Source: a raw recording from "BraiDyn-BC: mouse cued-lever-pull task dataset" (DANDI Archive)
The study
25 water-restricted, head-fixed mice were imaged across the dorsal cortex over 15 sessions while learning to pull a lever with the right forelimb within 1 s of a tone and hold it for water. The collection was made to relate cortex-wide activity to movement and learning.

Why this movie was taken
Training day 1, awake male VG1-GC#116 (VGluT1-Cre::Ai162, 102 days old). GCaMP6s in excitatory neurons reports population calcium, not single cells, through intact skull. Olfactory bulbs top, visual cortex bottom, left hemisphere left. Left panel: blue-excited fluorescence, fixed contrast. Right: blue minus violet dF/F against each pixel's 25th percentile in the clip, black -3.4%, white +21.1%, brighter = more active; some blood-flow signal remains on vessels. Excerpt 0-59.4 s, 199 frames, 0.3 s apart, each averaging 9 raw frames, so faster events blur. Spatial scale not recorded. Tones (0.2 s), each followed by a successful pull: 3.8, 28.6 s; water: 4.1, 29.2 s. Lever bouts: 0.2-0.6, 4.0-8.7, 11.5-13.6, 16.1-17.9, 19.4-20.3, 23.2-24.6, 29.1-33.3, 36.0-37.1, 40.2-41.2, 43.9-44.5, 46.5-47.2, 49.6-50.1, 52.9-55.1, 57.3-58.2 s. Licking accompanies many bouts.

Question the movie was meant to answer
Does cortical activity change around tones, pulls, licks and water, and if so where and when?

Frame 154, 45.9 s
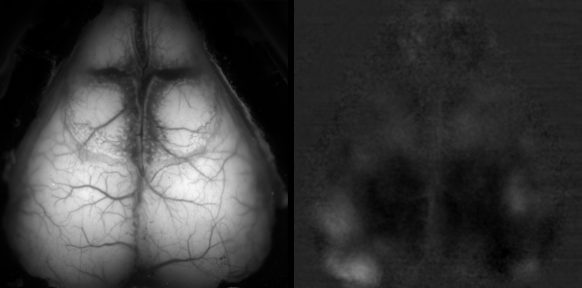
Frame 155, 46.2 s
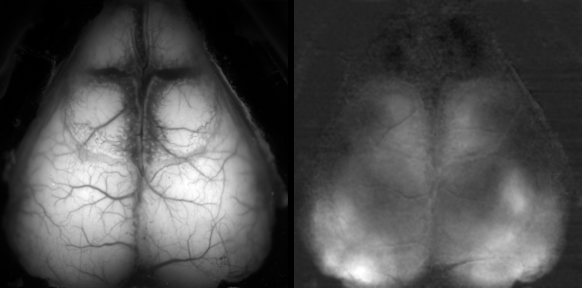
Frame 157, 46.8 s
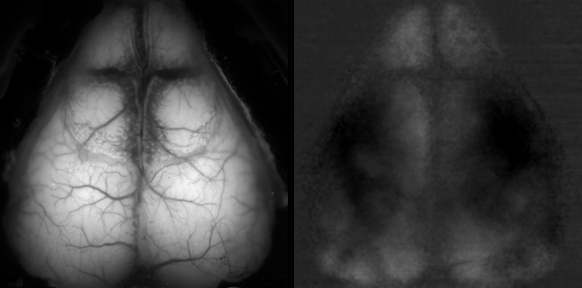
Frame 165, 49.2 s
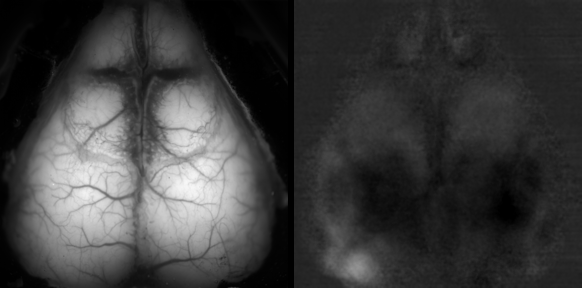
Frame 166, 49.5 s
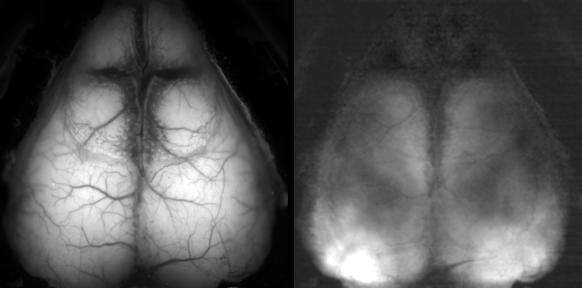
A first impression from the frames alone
Posterior surges grow out of a recurring left posterolateral visual focus. Seen: the left posterolateral visual edge is already active at 22.5, 45.6-45.9 and 49.2 s. Visual cortex on both sides and medial frontal cortex then jump within one 0.3 s step (22.8, 46.2, 49.5 s). At 45.6-46.2 s a small right barrel focus also persists and becomes a second peak. The clip opens at 0.0 s with the same left-weighted pattern. The notes say the calcium-sensitive signal carries the jump, with only about 1% change in the blood-sensitive one. Inference: a hyperexcitable focus that generalises through callosal and long-range links would give this order; so would a lateralised visual or eye-movement drive. Brief large events are known in some other GCaMP6 lines, but nothing here identifies one.

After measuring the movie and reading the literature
One mouse's brief visual-cortex flashes, no fixed focus
In three one-minute clips of one mouse, visual cortex lit up strongly for roughly half a second nine times, but the flashes led from the left in only four of nine, so they do not grow out of one fixed left-sided spot.

The tests that would settle the cause were not possible here: there is no eye, pupil or body video, no field potential, and nothing finer than 0.3 s. What follows is about one mouse.

The first reader saw the frames correctly. In the day-1 clip of mouse #116, visual cortex on both sides steps up by 10-15% at 22.8, 46.2 and 49.5 s, with about 6% in medial frontal cortex. In 3 of 3, a left posterolateral spot leads its right mirror in the preceding frame, above the 95th percentile of the clip's own left-right differences. Raw blue fluorescence shows the same lead, so the violet subtraction did not create it. The surge at 0.0 s is cut off.

A fixed left focus is not supported. In the same mouse on days 5 and 7, four of six surges lead from the right, one from neither side and one weakly from the left. Two day-5 surges are strongly one-sided in opposite directions. Even on day 1, three of six left-lead episodes led to no surge.

What survives is a set of nine brief surges in three sessions. With one detector for every movie (prominence at least 8%, width at most 0.85 s), eight of the nine are found and none in single clips of three other mice. Loosening the width to 1.0 s admits one event in #99, and to 1.2 s two in #99 and one in #105. Averaging can stretch a shorter event to this width but did not shorten slow ones in simulation. Specificity to this mouse is therefore suggested, not shown.

Six of nine surges begin within 0.7 s before a lever bout, all six bouts uncued (p=0.0035 corrected over windows). The three exceptions are all three day-5 events. Most bouts have no surge. I infer a short visual activation at arousal, eye or early body movement (45%). The timing counts against this: in #105 ordinary visual steps start after the bout in 12 of 13 cases, although the source paper notes that paws and nose can move before lever onset.

Epileptiform activity of a GCaMP line is possible (22%), as is a quiet-state wave (18%). The nearest paper opened, PMC5604087, describes brief flashes that are more frequent, anterolateral and nearly symmetric. The source paper states that its animals showed none, citing Fig. S2, which I could not see. New here is only the case, and it should first be checked in the archive's unbinned frames and videos.

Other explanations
1. Fixed left hyperexcitable focus generalising through callosal links (first reader): about 3%. For: left lead in 3 of 3 full day-1 surges, a left-lead episode 1.8 s before one day-7 surge. Against: right lead in 4 of 6 later events (-7.0, -1.9, -4.5, -4.6%), none in 1, weak left in 1; two day-5 surges strongly one-sided in opposite directions (laterality -0.66, +0.60). Not tested: latency below 0.3 s.
2. Aberrant or epileptiform GCaMP-line activity with variable origin: about 22%. For: large, brief, three days, one mouse of four, starting before bouts rather than after. Against: about 0.05 per s versus 0.1-0.5 Hz published; visual rather than anterolateral; two one-sided; source paper reports none. Not tested: field potential.
3. Quiet-state cortical wave ending in arousal and a pull: about 18%. For: somatosensory signal at 4th-9th percentile just before six of nine events. Against: the other three are at the 29th-43rd; no EEG or pupil tested.
4. Lateralised visual input, blink or saccade without body movement: about 8%. For: one-sided events in both directions. Not tested: eye video.
5. Optical, motion, blood-flow or processing artefact: about 4%. Against: shift <=0.05 px; same rise and lead in raw blue.

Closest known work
PMC5604087 (opened as passages), nearest: brief >10% dF/F wide-field flashes in some GCaMP6 mice, separated by prominence and width as here. Differs: 0.1-0.5 Hz, anterolateral maximum, usually weaker or absent in visual cortex, nearly always symmetric, LFP-matched; Ai162 not found in the passages and table read. 
PMC5550430 (opened as passages): brief interictal calcium events in awake visual cortex. Differs: drug-induced from one V1 focus, with LFP.
PMC6510533 (opened as passages): ongoing activity is bilateral, less so in monocular V1, which fits changing one-sided leads. Differs: no discrete half-second surges in the passages read.
PMC12307678 (source, opened as passages): states that no aberrant events were seen.
LEFT AS NEW: only the case: nine sparse, visual-dominant, side-changing surges in one VGluT1-Cre::Ai162 mouse over three days. Whether abnormal is open.

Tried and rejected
REJECTED AS CAUSE: motion; violet subtraction creating the left lead (raw blue shows it); saturation (frame 155 has no saturated pixel).
BINNING: simulation shows that 0.3 s averaging turns a 0.23 s transient into 0.36-0.65 s, and a 0.53 s one into 0.57-0.76 s; transients of 0.93 s and above stay at 0.92 s or more. Binning therefore cannot have made slow events look brief, but true width, peak and sub-frame order are lost.
DETECTOR SENSITIVITY: at prominence >=6% and FWHM <=0.85 s, #105 has one event (frame 117). At >=8% and <=1.0 s, #99 has one (frame 39). At >=8% and <=1.2 s, #105 has one and #99 two. Day-7 frame 49 passes only at <=1.2 s. The separation is clear for the three day-1 events, graded for the rest.
EXCERPTING: one about 1-min clip per session; absence in three other mice is weak.
CORRECTION: a check missed the smaller day-7 surges (jump threshold 5%). A check repeats it: listed surges followed L-lead episodes in 3/6, 0/6, 1/5 and R-lead episodes in 0/6, 2/12, 2/6 (days 1, 5, 7). The day-5 R-lead at 39.9 s preceded a left-dominant surge, so lead predicts poorly.
A check crashed; a check was truncated for #99, covered by checks. Searches gave no direct match; weak evidence.

